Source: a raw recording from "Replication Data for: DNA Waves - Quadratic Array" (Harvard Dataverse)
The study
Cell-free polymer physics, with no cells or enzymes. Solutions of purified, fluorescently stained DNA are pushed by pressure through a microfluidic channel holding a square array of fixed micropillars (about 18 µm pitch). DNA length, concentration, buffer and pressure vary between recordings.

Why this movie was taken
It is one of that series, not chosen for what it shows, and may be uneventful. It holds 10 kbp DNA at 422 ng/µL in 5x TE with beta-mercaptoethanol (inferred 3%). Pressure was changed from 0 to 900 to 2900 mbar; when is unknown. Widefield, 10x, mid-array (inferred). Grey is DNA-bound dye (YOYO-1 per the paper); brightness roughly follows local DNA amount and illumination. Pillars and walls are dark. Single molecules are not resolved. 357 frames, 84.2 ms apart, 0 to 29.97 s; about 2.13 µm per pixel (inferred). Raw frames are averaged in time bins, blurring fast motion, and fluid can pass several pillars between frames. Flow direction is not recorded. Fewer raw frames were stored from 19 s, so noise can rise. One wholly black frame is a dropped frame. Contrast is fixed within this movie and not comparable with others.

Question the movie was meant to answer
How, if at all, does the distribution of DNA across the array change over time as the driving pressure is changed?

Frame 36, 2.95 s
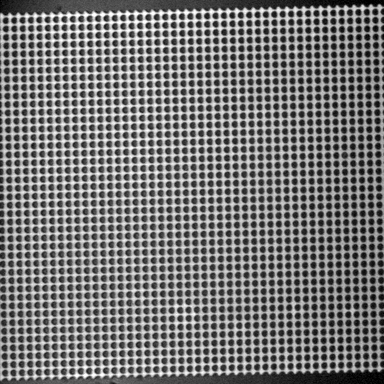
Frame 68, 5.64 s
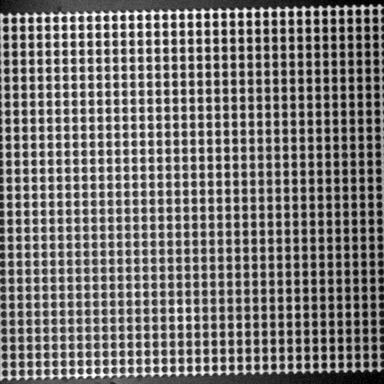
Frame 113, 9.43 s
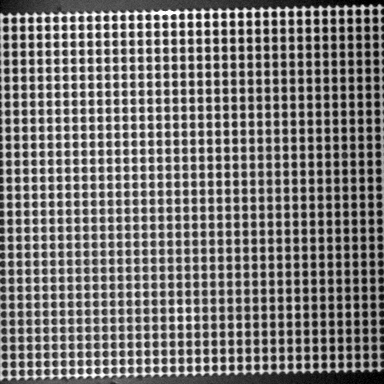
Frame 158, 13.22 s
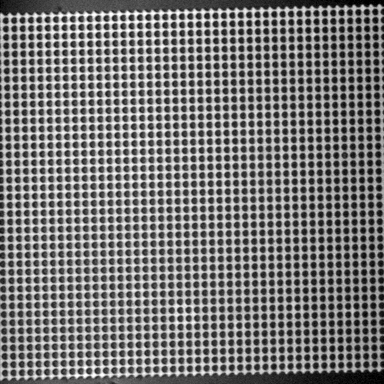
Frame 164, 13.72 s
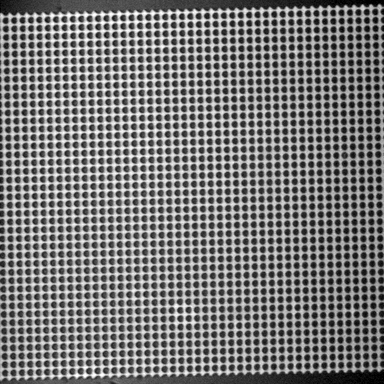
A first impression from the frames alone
The instant field-wide dimming may report DNA alignment rather than DNA loss. Seen: at 2.95 s and 13.81 s the whole field loses about 2-3% within one stored frame. Open lanes dim more than pillar shoulders (close to 9% at 3.8 s), and most of the first change reverses from about 5.7 s without a front. Established: intercalated dyes have transition dipoles roughly perpendicular to the DNA axis. Inference: coils aligned with flow in the image plane would turn some dipoles along the viewing axis and dim the signal. My estimate for perfect alignment under unpolarised light is about 25-30%, so a few percent needs only partial alignment. This fits the speed, simultaneity and greater effect in lanes. It would make brightness partly a map of stretching, so some poor lanes could be more stretched rather than emptier. Channel bulging or focus shift remains an alternative.

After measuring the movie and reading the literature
DNA glow dims at once when flow starts
At all three pressure increases seen in two movies, the whole picture of stained DNA flowing through tiny pillars dimmed by about 3% within one or two frames, too evenly to be DNA washing away as a front; whether the DNA lining up with the flow causes this was not tested, and some of the measurements speak against it.

The tests that would decide the cause (polarised emission, a solvent tracer, DNA too short to stretch) could not be run on the offered movies. Alignment is therefore untested, and several results speak against it as a full account.

What is seen is solid. In 3 of 3 pressure increases, in two movies, the signal averaged over whole lattice cells falls by about 3% within one or two frames: 3.1-3.3% at 2.95-3.03 s, 3.2% at 13.81 s, and 3.5% by 3.16 s in the 0 to 2000 mbar movie, against rest noise near 0.1%. Bands along the flow fall together. Three constant-pressure excerpts, with no step, show no such change. In the second step the outer rows dim more than the middle.

In this movie the first two frames dim nearly uniformly, pillars and, less, the outside wall included. Half a second later the lanes parallel to the flow are at -8.4% while gaps between pillars are at +1.3%. The harmonic across the lanes falls to 0.86 while the perpendicular one is unchanged, unlike defocus. Drift is negligible.

Rearranging DNA inside a cell should conserve the mean, and bulging should brighten, so the prompt loss asks for something else. A dipole simulation shows that modest alignment, order parameter near 0.1, would suffice, and sister work found polarised emission rising with flow speed.

Against this: at sustained 2000 mbar the cell mean returns to +0.3%, while streaking particles still cross up to 15.8 s, so dimming persists in only 1 of 2 sustained flows. On flow reduction only 1 of 2 brightens: the 2000 mbar release dims by about 3%. The rise at 5.7 s overshoots rest by 2.8%, which relaxing alignment cannot do; that it marks a flow cut is inferred from later speeds of 0.4-0.9 mm/s. At 500 mbar, with particles at 5.6 mm/s, the lane-to-gap ratio resembles rest.

I favour a composite: redistribution for the lasting lane pattern, an optical or depth change for the prompt loss with alignment the main part at about 30%, and a slower pressure-dependent offset. Time-binning could hide a very fast front, and widefield imaging cannot separate depth from orientation.

The nearest paper opened, PMC10893274, already reports alignment and DNA-poor zones in such arrays. What is left as new is the prompt, even dimming at a pressure step, for one DNA length and buffer. The Lab on a Chip paper could not be opened, but its record lists four polarisation recordings, so the answer may exist. The practical value is a caution about reading brightness as concentration at the few-percent level.

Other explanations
DNA redistribution within each cell: fits lanes -5.4%, shoulders brighter, cell mean +0.3% at steady 2000 mbar, and gaps -6% with lanes +2.8% at late slow flow. By itself it cannot lower the cell mean. 85% as contributor, probably the main cause of the lasting lane deficit.
Channel bulging: more depth should brighten, wrong sign for the initial dimming, but fits pillar-region signal of about +5.8% at 2000 mbar that mostly vanishes within 0.3 s at 19.7 s. It does not explain the main movie brightening at 5.7 s. Untested; about 50% as contributor.
Focus shift or blur: an isotropic gain+blur+haze fit explains 0.69 of the change at 2.95-3.1 s, mostly as uniform gain, but 0.30 at 3.6-4.3 s and 0.21-0.43 in the other movie's flowing states. It predicts equal change in both lattice harmonics, unlike a check. Not excluded for the first two frames; 15%.
Lamp or camera dip: first two frames are near uniform and the wall dims too, which favours it there; but at 3.16 s in the other movie lanes are -9.1%, gaps +0.3%, pillars +2.0%. 5%.
Bleaching or dye loss: about 0.1% drift in 2.8 s at rest and fast reversal. <5% for the dimming; less-bleached inflow might add to the overshoot.
DNA-poor fluid arriving: no x-gradient at onset. <5%.
Lateral drift: <=0.07 px, excluded.

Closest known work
Nearest opened: PMC10893274, same group, quadratic array, 10.9 um deep, YOYO-1 lambda DNA 400 ug/mL in 5x TE. Polarisation ratio near 0 at low flow and larger at high flow; DNA-poor zones and vortices form in the gaps. Same: flow alignment and redistribution. Differs: lambda not 10 kbp, ratio images rather than unpolarised brightness, no pressure-step dimming in the passages read. Left as new: only the size, speed and evenness of the prompt dimming at a step, for 10 kbp DNA.
PMC10603618 (opened): triangular pillars; fluorescence read as local DNA concentration; dead zones, then vortices as speed rises. No orientation contribution to brightness in the passages read.
PMC9611613 (opened in part): same laboratory, 10x NA 0.45, Optosplit polarisation; unstable streams in DLD arrays. No step dimming in the passages read.
PMC6274506 (abstract only): PDMS channels with obstacles bulge under flow.
PMC10671323 (abstract only): flow linear dichroism of DNA, the optical principle behind alignment signals.

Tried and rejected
Lane velocimetry by frame-pair correlation and shift-and-add: no reliable speed at 3-5.6 s or 20-24 s, although it recovered the 0.94 mm/s particle at 10-11.5 s. Flow state at those times, including the cut at 5.7 s, is therefore inferred.
Isotropic gain+blur+haze as a full account: rejected after the first two frames.
Lane-to-gap ratio across pressures: 1.165 at 200, 1.152 at 500, 1.051 at 1500 mbar. At 500 mbar particles move 5.6 mm/s yet the ratio lies between the two rest values (1.11, 1.17), which gives alignment in lanes no support; gap depletion confounds it.
Claim that cutting flow always brightens: rejected, 1 of 2.
Could processing have produced it? Time-binning blurs fast motion and may hide a front faster than a bin or two, so evenness along x is not absolute proof against advection; it cannot create a persistent dimming. Widefield summing over depth cannot tell depth loss from alignment. Fixed contrast leaves the black level unknown, so percentages are approximate; full-white pixels were 0.23% of one frame, too few for a 3% loss. Fewer raw frames from 19 s affect neither step. The dropped frame is at about 19 s. The three constant-pressure excerpts leave out their onset.

